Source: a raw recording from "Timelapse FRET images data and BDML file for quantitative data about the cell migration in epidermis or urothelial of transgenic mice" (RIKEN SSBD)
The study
The authors use intravital two-photon imaging to compare cell movement in ear epidermis and bladder urothelium of anaesthetised adult mice expressing the ERK FRET sensor EKAREV, in the nucleus or cytoplasm. Tissue is unwounded, needle-wounded (skin) or laser-ablated (bladder); some wounded mice received the MEK inhibitor PD0325901 during imaging.

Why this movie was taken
It is one of the unwounded ear epidermis recordings; its file name says it was used to track nuclear displacement. The mouse expresses nuclear EKAREV-NLS, and no wound or drug is recorded. Grey is the CFP channel alone (840 nm excitation), not a ratio, so brightness does not report ERK activity. Single panel, 512 x 512 pixels, 0.621 µm/pixel (about 318 µm across); 64 frames about 10 min apart, 0 to 629 min, true times off even spacing by up to 6 min. Black frames 5, 13, 25, 26, 29, 30, 36 and 37 are missing time points. Each frame is one optical plane, apparently chosen from a z-stack; focus varies, so layer and brightness can change for optical reasons. Not aligned: whole-field jumps may be animal or stage motion. Lightly smoothed, fixed contrast, gamma 0.7. Structures other than nuclei are unlabelled.

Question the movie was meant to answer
How much, if at all, do nuclei in unwounded ear epidermis change position over about 10 h?

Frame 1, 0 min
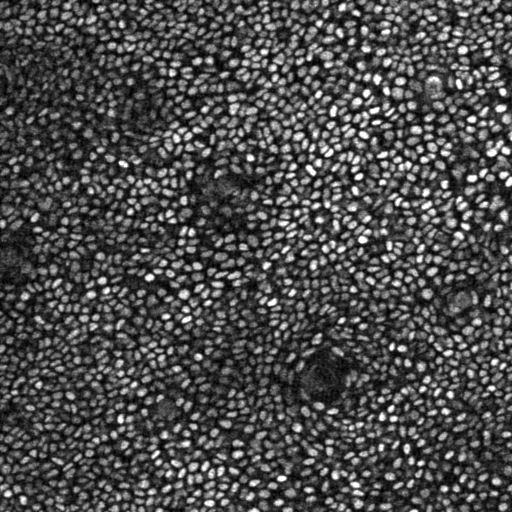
The basal keratinocytes of the ear epidermis form a continuous, tightly packed sheet, seen here almost face-on through their EKAREV-NLS-filled nuclei. The small (roughly 5-7 µm), closely spaced oval nuclei suggest mostly the basal layer, since suprabasal nuclei are typically larger, flatter and sparser. Basal cells are normally held to the basement membrane by integrins and hemidesmosomes, and to each other by cadherin junctions and desmosomes. They renew the skin by dividing and sending differentiating daughters upward, so even resting tissue could show local shuffling. In wounded epidermis, waves of ERK activity spread from the wound edge and accompany directed migration. This unwounded sheet provides the baseline: do nuclei move when no free edge invites them?

At the start the sheet is intact, with no gap. Nuclear long axes share a modest bias across the whole field (order about 0.35, where 0 is random and 1 is parallel). Skin tension could tilt them this way, as could the optics, and the bias alone does not show migration. Around a dark disc about 35 µm across, probably a hair follicle, elongated nuclei instead curve along the wall, which organises its neighbours. Smaller round structures may be other follicles and could serve as landmarks for separating cell movement from whole-field shifts. Uneven nuclear brightness probably reflects reporter level and depth, and one frame cannot reveal movement.

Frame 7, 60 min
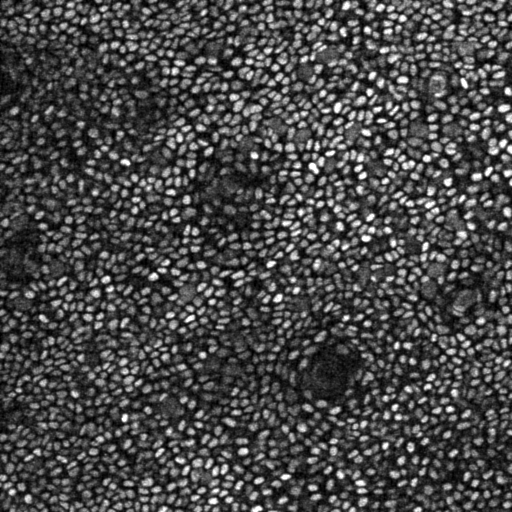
The sheet holds its place while a cohort of its cells probably enters mitosis together. From 10 min onward, and sharply between 30 and 50 min, scattered basal-layer positions show dim, round, evenly filled bodies about 12-14 µm wide, far larger than a nucleus. When the nuclear envelope breaks down, an NLS reporter spreads through the cell, and a dividing keratinocyte rounds up, which would produce this look. Several sites support this: a single compact, often bright nucleus is still present at 30 min, and by 50 min one swollen body stands in its place while the surrounding nuclei stay in focus. A depth change would not pick out single cells in this way. Chromosomes are unlabelled and few outcomes are visible yet, so cell death is not excluded. The rising number, at least twenty by 60 min, might mean many cells enter M phase together or that mitosis is slowed.

Nuclei keep their neighbours and mostly shift about 1-3 µm in a shared direction. Once that common shift is removed they move only about 0.6 µm, so this is tissue or stage drift rather than migration. The two small ringed structures persist all hour, as does a dim disc below and to the left of the large follicle, so these are not part of the new cohort.

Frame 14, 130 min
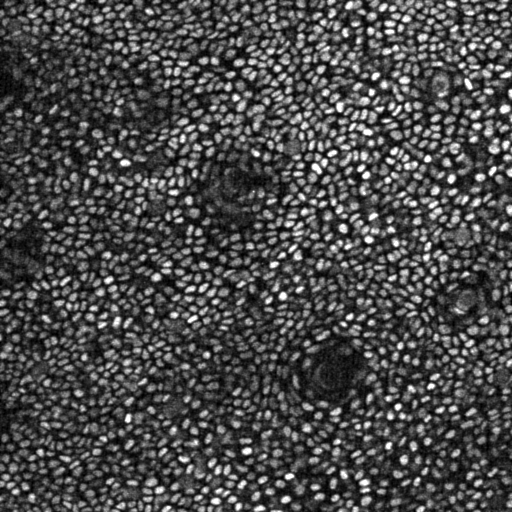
Most of the swollen, dim cells complete division: the twenty or more bodies at 60 min thin out through 80-100 min, and only a handful remain at 130 min. At several sites the outcome can be followed. Below and to the left of the central follicle, one round nucleus became a body seen at 50-80 min, which stretched at 80 min and then resolved by 90-100 min into two compact nuclei facing each other. A cell above and to the right of that follicle and another below the upper-right follicle did the same within about 30-50 min. Daughter nuclei reimporting the NLS reporter would produce this sequence. It argues against a lasting mitotic block, and no gaps are left behind, which argues against widespread death. One dim disc below and to the left of the large follicle, present since the start, does not resolve, so not every such body need be a dividing cell.

These divisions barely disturb the sheet. Nuclei keep their neighbours and shift about 2 µm over 70 min in a shared direction, with only about 0.6 µm of individual movement and no sign of migration. The two small ringed structures also persist, which favours fixed appendages, probably follicles.

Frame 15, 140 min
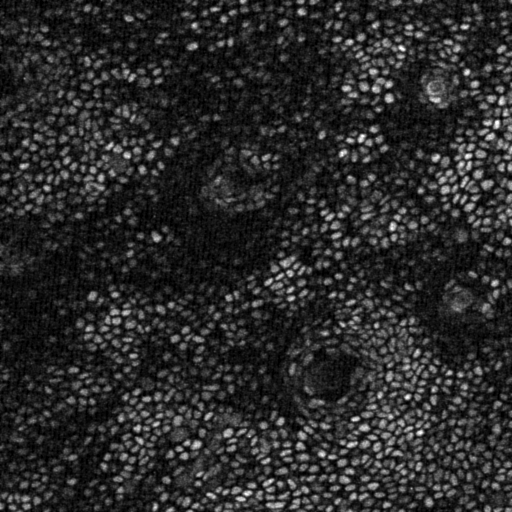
The epidermis has almost certainly not lost cells here. The optical plane has dropped relative to the tissue, probably into the upper dermis in places. Within one 10 min interval, basal nuclei vanish across broad, connected areas, while the remaining patches stay tightly packed with normal oval nuclei. Neither death nor migration would plausibly clear so many cells that fast without debris or crowding at the patch edges. The patchwork probably reflects the undulating underside of the epidermis, with basal cells staying in view where it dips lower.

The follicles support this: the small ringed structures now stand out as concentric cell layers surrounded by nearly empty tissue, as hair follicles would when cut below the surface. The dim round area nearer the middle also shows a nucleated wall, so it is probably another follicle. Most of these anchors shift only about 1-2 µm. The upper-right one is offset by about 5 µm, as a slanted shaft cut deeper would be.

Most individual nuclei cannot be matched across this step, so it gives no measure of cell displacement. Where surviving patches still match the earlier pattern, they lie within about 1 µm of where they were. The dip does not explain the earlier division wave, in which single nuclei turned into swollen bodies and then pairs among neighbours that stayed in focus.

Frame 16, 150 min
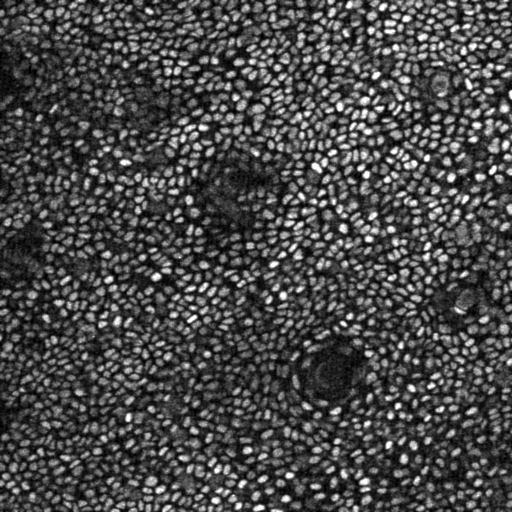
The basal sheet was intact all along. Within 10 min, tightly packed oval nuclei again fill nearly all the areas that looked empty, far faster than keratinocytes could divide or crawl back in. They are the same nuclei: the pattern at 130 min returns almost one for one, with individual nuclei only about 0.4 µm from their earlier positions. This shows that the optical plane dipped below the epidermis and has now returned to the same layer, and that cells kept their places meanwhile.

The follicles also return to within about 2 µm of where they stood at 130 min. Their larger, unequal offsets at 140 min probably came from slanted shafts cut at different depths, not from cell movement. Nuclei cannot be followed through the dip itself, but matching across it links the sheet before and after.

Only a modest number of dim, swollen bodies lie among the compact nuclei, so the wave of division has indeed passed its peak. One on the right side, about 11 µm wide, stands at the same place at 130 and 150 min. A single bright nucleus lay there until 100 min, so this is probably another cell in mitosis.

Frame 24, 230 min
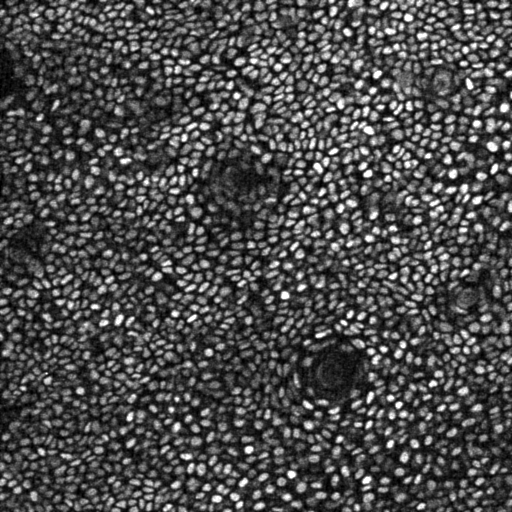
The basal sheet is essentially static over these 80 min: cells keep both place and neighbours. Distinctive nuclei, such as the bright pair between the central and upper-right follicles and the elongated nucleus beside the upper-right follicle, move only about 0-2 µm. The follicles shift by a similar amount, so much of even this is probably tissue or stage drift, leaving about 0.5 µm of individual movement. Tight junctional and basement-membrane attachment, with no free edge to move into, would explain such stability.

Turnover continues within it. A bright nucleus beside the upper-right follicle is still compact at 200 min. By 210 min a dim, rounded body about 12 µm wide has replaced it, and it persists at 230 min. Near the left edge, a body seen at 150-180 min gives way to two compact nuclei by about 190-210 min. Near the lower edge, bodies around 160-210 min also resolve into compact nuclei. The right-side body already present at 130 min gives way to small nuclei by 170 min. Scattered, asynchronous mitoses fit these sequences.

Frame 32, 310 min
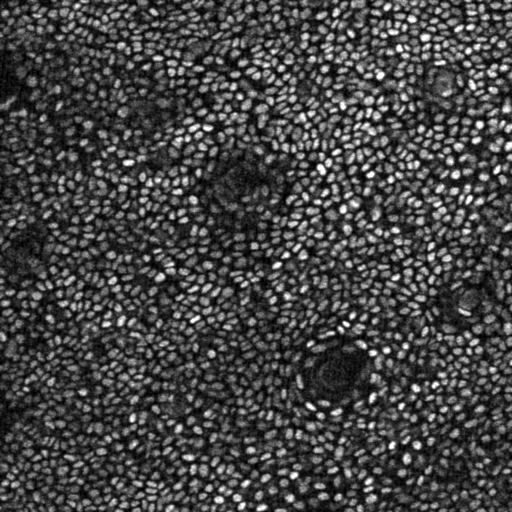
The basal sheet stays anchored while individual cells divide within it. Over 80 min, recognisable nuclei, including the bright pair between the central and upper-right follicles, keep their neighbours and move only about 1-2.5 µm, mostly in the same direction as the follicles. That points to tissue or stage drift, with little or no migration.

The dim body beside the upper-right follicle is gone by 260 min, with two small nuclei lying in its place. By then two others, about 11-14 µm wide, have appeared among the interfollicular cells below and to the left of that follicle, each where one rounded nucleus lay at 230 min. One is seen from 260 to 300 min, looks wider at 300 min, and gives way at 310 min to smaller nuclei lying side by side; the other still shows faintly. Lifetimes of tens of minutes and staggered timing support asynchronous mitosis, with daughters reimporting the NLS reporter. The widening is probably the cell elongating to divide, although chromosomes are unseen and missing frames blur the exact onset. Neighbours rearrange very little around these sites, so turnover seems to be absorbed locally.

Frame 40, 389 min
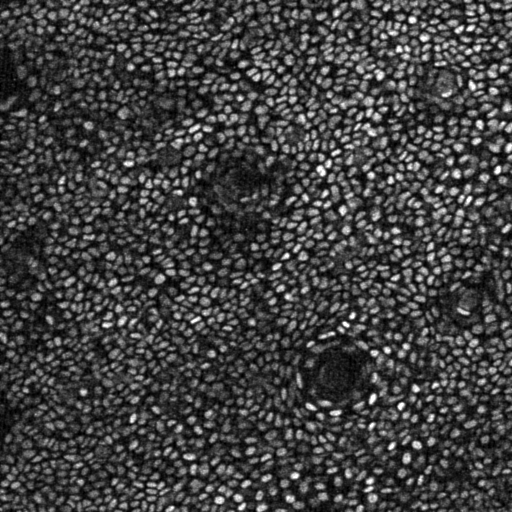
The basal sheet remains locked in place while a new scatter of cells probably enters mitosis. Distinctive nuclei, including the bright pair between the central and upper-right follicles, keep their neighbours and end within about 1-2 µm of where they were. The follicles are just as stable, so any active migration is too small to separate from tissue drift.

Just above and to the right of the central follicle, one nucleus is still near normal size at 310 min and has dimmed by 339 min. By 369 min a dim, round body about 12 µm wide sits there, and it persists at 389 min. To the left of the same follicle, another single nucleus is replaced by a similar body over the same period. Envelope breakdown releasing the NLS reporter into a rounding cell would explain these sequences. Fainter bodies also appear by 389 min among interfollicular cells farther right. They could be cells entering mitosis later, or a slight depth change. These cells have not yet produced daughters, and the surrounding nuclei barely rearrange, suggesting that rounding is accommodated locally.

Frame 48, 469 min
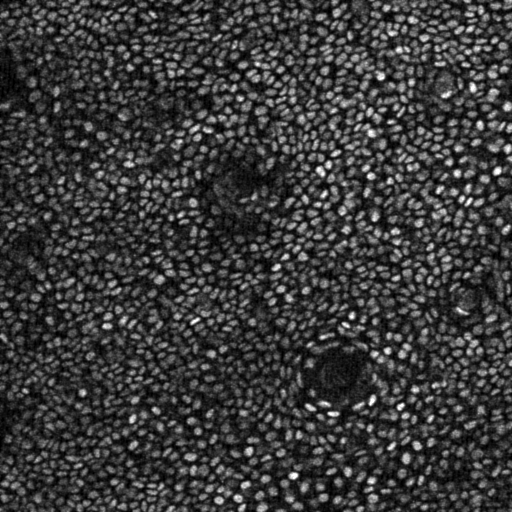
The basal sheet stays anchored as the probable divisions seen at 389 min run their course. The bright pair between the central and upper-right follicles, like other distinctive nuclei, ends within about 1 µm of its starting place, with the same neighbours. The follicles are equally steady, leaving no directed migration to detect.

The rounded cell above and to the right of the central follicle resolves at 399-409 min into two narrow, parallel nuclei, as daughters reimporting the reporter would look. The one to the left of that follicle follows by about 419-429 min with a similar pair. A fainter body farther right lasts at least until 419 min and is replaced by 469 min. Another, below and to the left of the upper-right follicle, replaces a compact nucleus from 399 to 429 min and has given way to small nuclei by about 439-449 min, while a new one, about 11 µm wide, lies near the upper edge at 469 min. Staggered mitoses fit these sequences.

One curved nucleus partly encircling a dark centre lasts through the whole interval, and a similar arc has been visible there since about 110 min. That is far too long for a mitosis. It may be a cell bent around an unlabelled neighbour.

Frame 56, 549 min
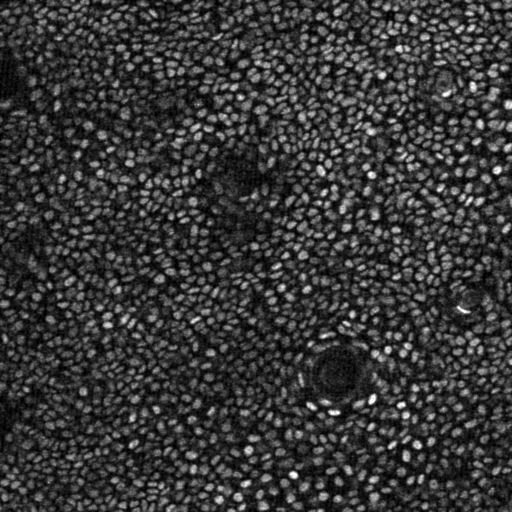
The basal sheet remains anchored. From 469 to 549 min, distinctive nuclei, such as the very bright one below and to the left of the large follicle and those between the central and upper-right follicles, end within about 1 µm of where they began, with the same neighbours. The follicle walls hold equally still, so there is no migration to separate from drift.

At 509 min nuclei briefly look larger and more widely spaced, then recover by 519 min. The bright nuclei keep their places, so this is a small depth change, not cell swelling or loss.

A few cells probably divide. The body near the upper edge stays until about 499 min and gives way to compact nuclei by 509-519 min. Above and to the left of the central follicle, another is seen from 489 to 519 min and has resolved by 529 min. About midway between the central and upper-right follicles, compact nuclei still visible at 539 min give way to a dim, rounded body about 10 µm wide at 549 min, as expected if the NLS reporter escaped a dismantling nucleus. With only one time point, a depth change could also explain that last one.

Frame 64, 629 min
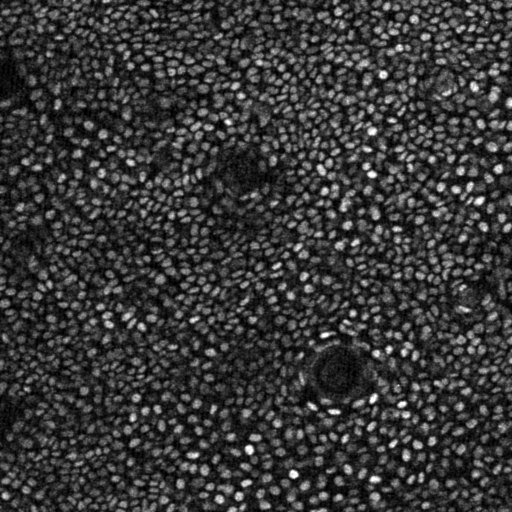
The basal sheet ends the recording still anchored, while a second, smaller group of its cells probably enters mitosis. From 549 to 629 min, distinctive nuclei, including the bright ones between the central and upper-right follicles and the one below and to the left of the large follicle, stay within about 1 µm and keep their neighbours. The follicle walls shift about 1-2 µm at most. Nuclei look rounder and follicle crescents dimmer at 629 min, probably from a slight depth change.

The faint body seen at 549 min fades by 579 min and has given way to compact nuclei by 589-599 min. At least seven other single nuclei, scattered over the field, are replaced by dim bodies between 559 and 609 min. One between the right-hand and central follicles swells at 569 min and resolves by 609 min into two curved nuclei facing each other, strong evidence of division. Others, including one 12-14 µm wide just above and to the right of the central follicle from about 599 min, are unresolved at 629 min. Because each follows one nucleus among steady neighbours, depth alone does not explain them.

Over about 10 h the tissue drifted roughly 7 µm as a whole. Nuclei that could be followed throughout moved only about 1.6 µm (median) relative to their neighbours, and the match between 130 and 150 min bridges the depth change. I find no migration, and divisions were absorbed locally.

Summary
The unwounded ear epidermis behaves as an anchored sheet that replaces cells without large-scale movement. Its closely packed nuclei, filled by EKAREV-NLS, suggest basal keratinocytes, which are known to be held by basement-membrane adhesions and cell-cell junctions. Twenty or more dim, swollen bodies were present by 60 min and only a handful remained at 130 min. At traced sites a single nucleus gave way to such a body for about 30-50 min and then to two compact neighbouring nuclei, so most are probably mitotic cells whose reporter escaped the nucleus. At 140 min most of the sheet vanished in patches and follicles stood out in cross-section. By 150 min the same nuclei were back in the same places, so the imaging plane had dipped below the epidermis and no cells were lost. From 150 min, swollen bodies came and went in ones and twos (for example 210-230, 260-300, 369-389 and 399-429 min), several leaving paired nuclei. A second, smaller group appeared between about 560 and 629 min. One dim disc lasted from 0 to about 160 min, so not every such body need be a mitosis. I never saw cells leave upward.

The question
Nuclei barely change position relative to the tissue. The whole field drifts about 7 µm over 10.5 h, roughly 5 µm of it by 230 min and mostly in one direction. The follicles move with it, so this looks like tissue or stage motion. With shared drift removed, nuclei move about 0.5 µm per 80 min. Those that could be followed from start to end, about half of those in view at the start, moved only about 1.6 µm (median) relative to their neighbours. The 140 min frame itself cannot be used, but nuclei at 130 and 150 min match almost one for one. The movie therefore answers clearly against large or directed migration over the full recording. Movement between layers and the behaviour of nuclei that could not be followed remain unmeasured.

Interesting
1. Divisions cluster in the first 90 min, continue sparsely, and rise again a little after 560 min. In other work on steady-state mouse ear skin, periods rich in divisions coincide with frequent bursts of spreading ERK activity, and divisions are about twice as common inside those bursts (PMC4337632), so local ERK bursts might group divisions here. I am confident that many bodies are mitoses, less about what synchronises them. Full z-stacks with labelled histone H2B and the FRET ratio, with and without MEK inhibitor, would test it.

2. Elongated nuclei curve around the large follicle, and crescents line smaller ones at 469 min, while nuclei elsewhere share a modest tilt. The pattern is clear, but its cause is not: tissue tension, simple wall geometry or, for the shared tilt, the optics could produce it. Laser cuts around and across the follicle, with recoil measured, would separate tension from geometry.

3. One curved nucleus partly encircled a dark centre from about 110 min until at least 509 min, far longer than any probable mitosis. The cell may bend around an unlabelled neighbour, such as an immune cell, or have engulfed one. My confidence is low. Membrane and immune-cell labels imaged in three dimensions would decide.

